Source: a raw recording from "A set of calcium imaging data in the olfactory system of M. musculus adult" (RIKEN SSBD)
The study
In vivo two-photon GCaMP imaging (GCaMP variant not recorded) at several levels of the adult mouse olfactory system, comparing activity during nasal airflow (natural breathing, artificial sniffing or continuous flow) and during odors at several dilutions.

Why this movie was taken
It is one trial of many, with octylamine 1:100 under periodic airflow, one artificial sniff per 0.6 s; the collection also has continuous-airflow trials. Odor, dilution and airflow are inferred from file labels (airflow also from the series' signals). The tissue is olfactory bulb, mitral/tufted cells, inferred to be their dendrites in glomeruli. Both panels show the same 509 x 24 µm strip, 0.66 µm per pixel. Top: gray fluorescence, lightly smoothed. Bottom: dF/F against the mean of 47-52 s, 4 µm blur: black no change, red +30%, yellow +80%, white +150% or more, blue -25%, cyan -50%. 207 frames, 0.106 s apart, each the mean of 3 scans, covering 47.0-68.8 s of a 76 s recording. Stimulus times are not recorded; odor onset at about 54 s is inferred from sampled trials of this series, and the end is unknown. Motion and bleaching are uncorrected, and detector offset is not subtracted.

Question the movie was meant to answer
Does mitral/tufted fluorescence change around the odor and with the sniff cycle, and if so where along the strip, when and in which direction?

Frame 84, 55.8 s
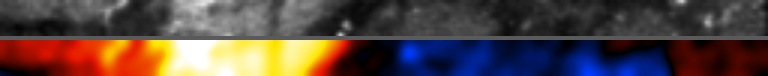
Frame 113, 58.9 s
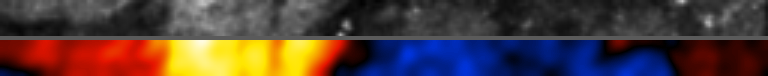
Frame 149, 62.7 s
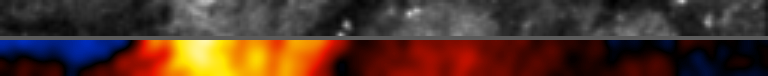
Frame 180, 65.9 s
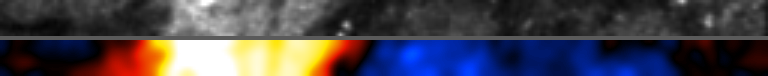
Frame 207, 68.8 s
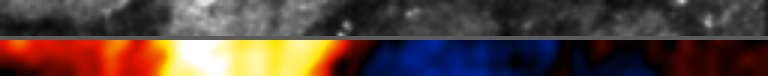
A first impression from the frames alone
The odor map inverts at offset, then a weaker copy of the odor map returns 6-8 s later. Seen: during odor the opposite-end tuft, fourth tuft and far-end neuropil are up and the mid-strip tuft is reduced. At about 61-63 s the opposite-end tuft is suppressed and the mid-strip tuft raised. By 67-68.8 s the opposite-end tuft is up again (crests about 28%), the fourth tuft is strong, the far-end neuropil is slightly positive and the mid-strip tuft is below its mean even at crests. The sequence is odor pattern, inverse, partial reinstatement. The copy is incomplete: the fourth tuft never fell below its mean, and the neighbour of the mid-strip tuft still peaks slightly above its mean. The notes treat these as separate aftermaths. Inference: one cause could link them, namely residual octylamine (amines tend to adsorb to surfaces and mucus) acting on sensory neurons that first adapted and then recovered. A network after-image or slow drift is also possible.

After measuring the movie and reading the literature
Smell map partly returns with altered timing
In three recordings of one strip of mouse olfactory bulb, part of the smell pattern came back 5-8 seconds after the odor stopped, but in the two recordings with sniff-like airflow the strongest spot then peaked between sniffs instead of with them.

What is missing comes first: no blank-air, other-odor, other-animal or sensory-axon recording was available, nor airflow or odor traces, and the excerpt ends at 68.8 s. The cause is therefore untested. All counts below come from three octylamine trials of one strip.

During odor the opposite-end tuft (T1), fourth tuft (T4) and far-end neuropil brighten. When odor ends near 60.6 s, T1 falls 20-25% below baseline in 3 of 3 trials and T4 drops but stays high. By 67-68 s T1, T4 and neuropil are all above baseline again in 3 of 3, well outside their pre-odor range. Without T4, the late profile correlates 0.86, 0.91 and 0.72 with the odor profile.

Several measurements narrow the reader's claim. The map does not invert as a whole: T4 stays up in 3 of 3, and the mid-strip rise is strong only in the two periodic trials. The return is not a uniformly weaker copy: T1 regains 17-20% of its odor response, T4 72%, 72% and 131%. The mid-strip tuft, low late in 3 of 3, was not reduced during odor under continuous flow. Without T4 and T1, pre-odor windows already correlate up to 0.57, and within T1 the late match is only 0.34-0.67.

Timing is the most informative difference. In the two periodic trials T4 moved with the mid-strip tuft in 32 of 32 cycle-length windows before and during odor, and against it in 18 of 18 afterwards, in both display panels. Against a fixed clock it is T4 that shifts, by about 280-300 of 599 ms. Against uniqueness, T4 and the mid-strip tuft are opposite in 7 of 7 windows during odor in the continuous trial, where the odor response itself is pulsed.

I infer persistent drive in T4 with a dip at each air puff, which fits reported activity-dependent suppression (PMC6597857), but a delayed excitatory response would look alike. Residual octylamine could supply the drive; its simplest form predicts peaks near the odor phase. Separate aftermaths remain equally open.

Motion (<=0.35 pixel), saturation, colour inversion, blur and frame averaging do not explain the return or flip. Slow drift may add to the mid-strip decline, and stray T4 light to its surroundings.

The nearest paper opened is PMC8059884, with slow, glomerulus-specific post-odor glutamate. Patterson et al. 2013, whose title names an odor afterimage, could not be opened. What is left as new is the undershoot-then-return in one tuft and the inverted sniff phase in another, not found in print.

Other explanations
1. Residual octylamine with sensory neurons adapted then recovered (first reader). For: T1 undershoots then climbs with similar timing under both flow regimes (zero crossing 65.0, 64.6, 65.5 s). Against in its simple form: T4 should peak near its odor phase but is opposite in 18 of 18 windows; gains unequal; T4 exceeds its odor mean under continuous flow, though odor there was pulsed. A mucus reservoir diluted by each puff, or a strongly delayed weak-odor response, could rescue it. About 35%; overlaps with the best explanation as the source of drive.
2. Independent aftermaths: T4 after-discharge, T1 rebound, neuropil spread. For: different gains, phases and time courses; weak within-T1 match. Against: jointly reproducible in 3 of 3. About 35%.
3. Slow drift, bleaching, motion: motion <=0.35 px; mixed signs; pre-odor windows lack T1/T4 change. About 5% for the return, more for the mid decline (-6 to -9%), which is not separated from drift.
4. Out-of-focus light from T4: the dark gap beside it stays up 8-15% late, so local spread is likely; it cannot explain T1's earlier undershoot but may add to neuropil. 
5. Mid burst near 60.9 s: release from inhibition or a flow/valve event; undecided.

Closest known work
Nearest OPENED (by passages): PMC8059884: glutamate onto mitral/tufted dendrites sometimes stays raised and returns slowly to baseline after offset, differing between glomeruli. Same: glomerulus-specific after-signal. Left as new against it: undershoot then return in one tuft, and inverted sniff phase in another (2 of 2 periodic trials).
Other opened papers (by passages): PMC6597857, clean-air and activity-dependent suppression of mitral/tufted cells, a possible mechanism; PMC3578271, OFF responses in juxtaglomerular cells; PMC6397952, responses to concentration decrements; PMC8474650, mitral/tufted adaptation with recovery time left open.
NOT opened: PMC3761593 (Patterson, Lagier & Carleton 2013; not in the open collection), probably the closest: its title says odor representations 'persist as an odor afterimage'. Whether it shows undershoot, return or phase inversion is unknown. Matsumoto et al. 2009, persistent mitral discharge, title only.

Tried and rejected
- Whole-strip correlation as the test: T4 dominates it (+0.86 during the supposed inversion).
- Whole-map inversion: rejected; T4 stays up in 3 of 3.
- Uniformly weaker copy: rejected by unequal ratios.
- Correlation without T4 and T1: weak evidence, since pre-odor windows reach 0.57.
- Phase flip from clipping or colour-map inversion: rejected; the gray panel gives the same 18 of 18. From a shifting reference: rejected by the fixed clock. 3-scan averaging to 0.106 s gives about 5.7 samples per 0.6 s cycle, too fine to turn in-phase into opposite phase.
- The 4 um blur cannot carry T4 to T1's far side or the neuropil.
- Baseline division scales but does not invert a rhythm. It inflates dim T4, so its percentages are not comparable with other tufts.
- The excerpt ends at 68.8 s of 76 s: T1 and neuropil are still rising, so peak and duration are unknown.

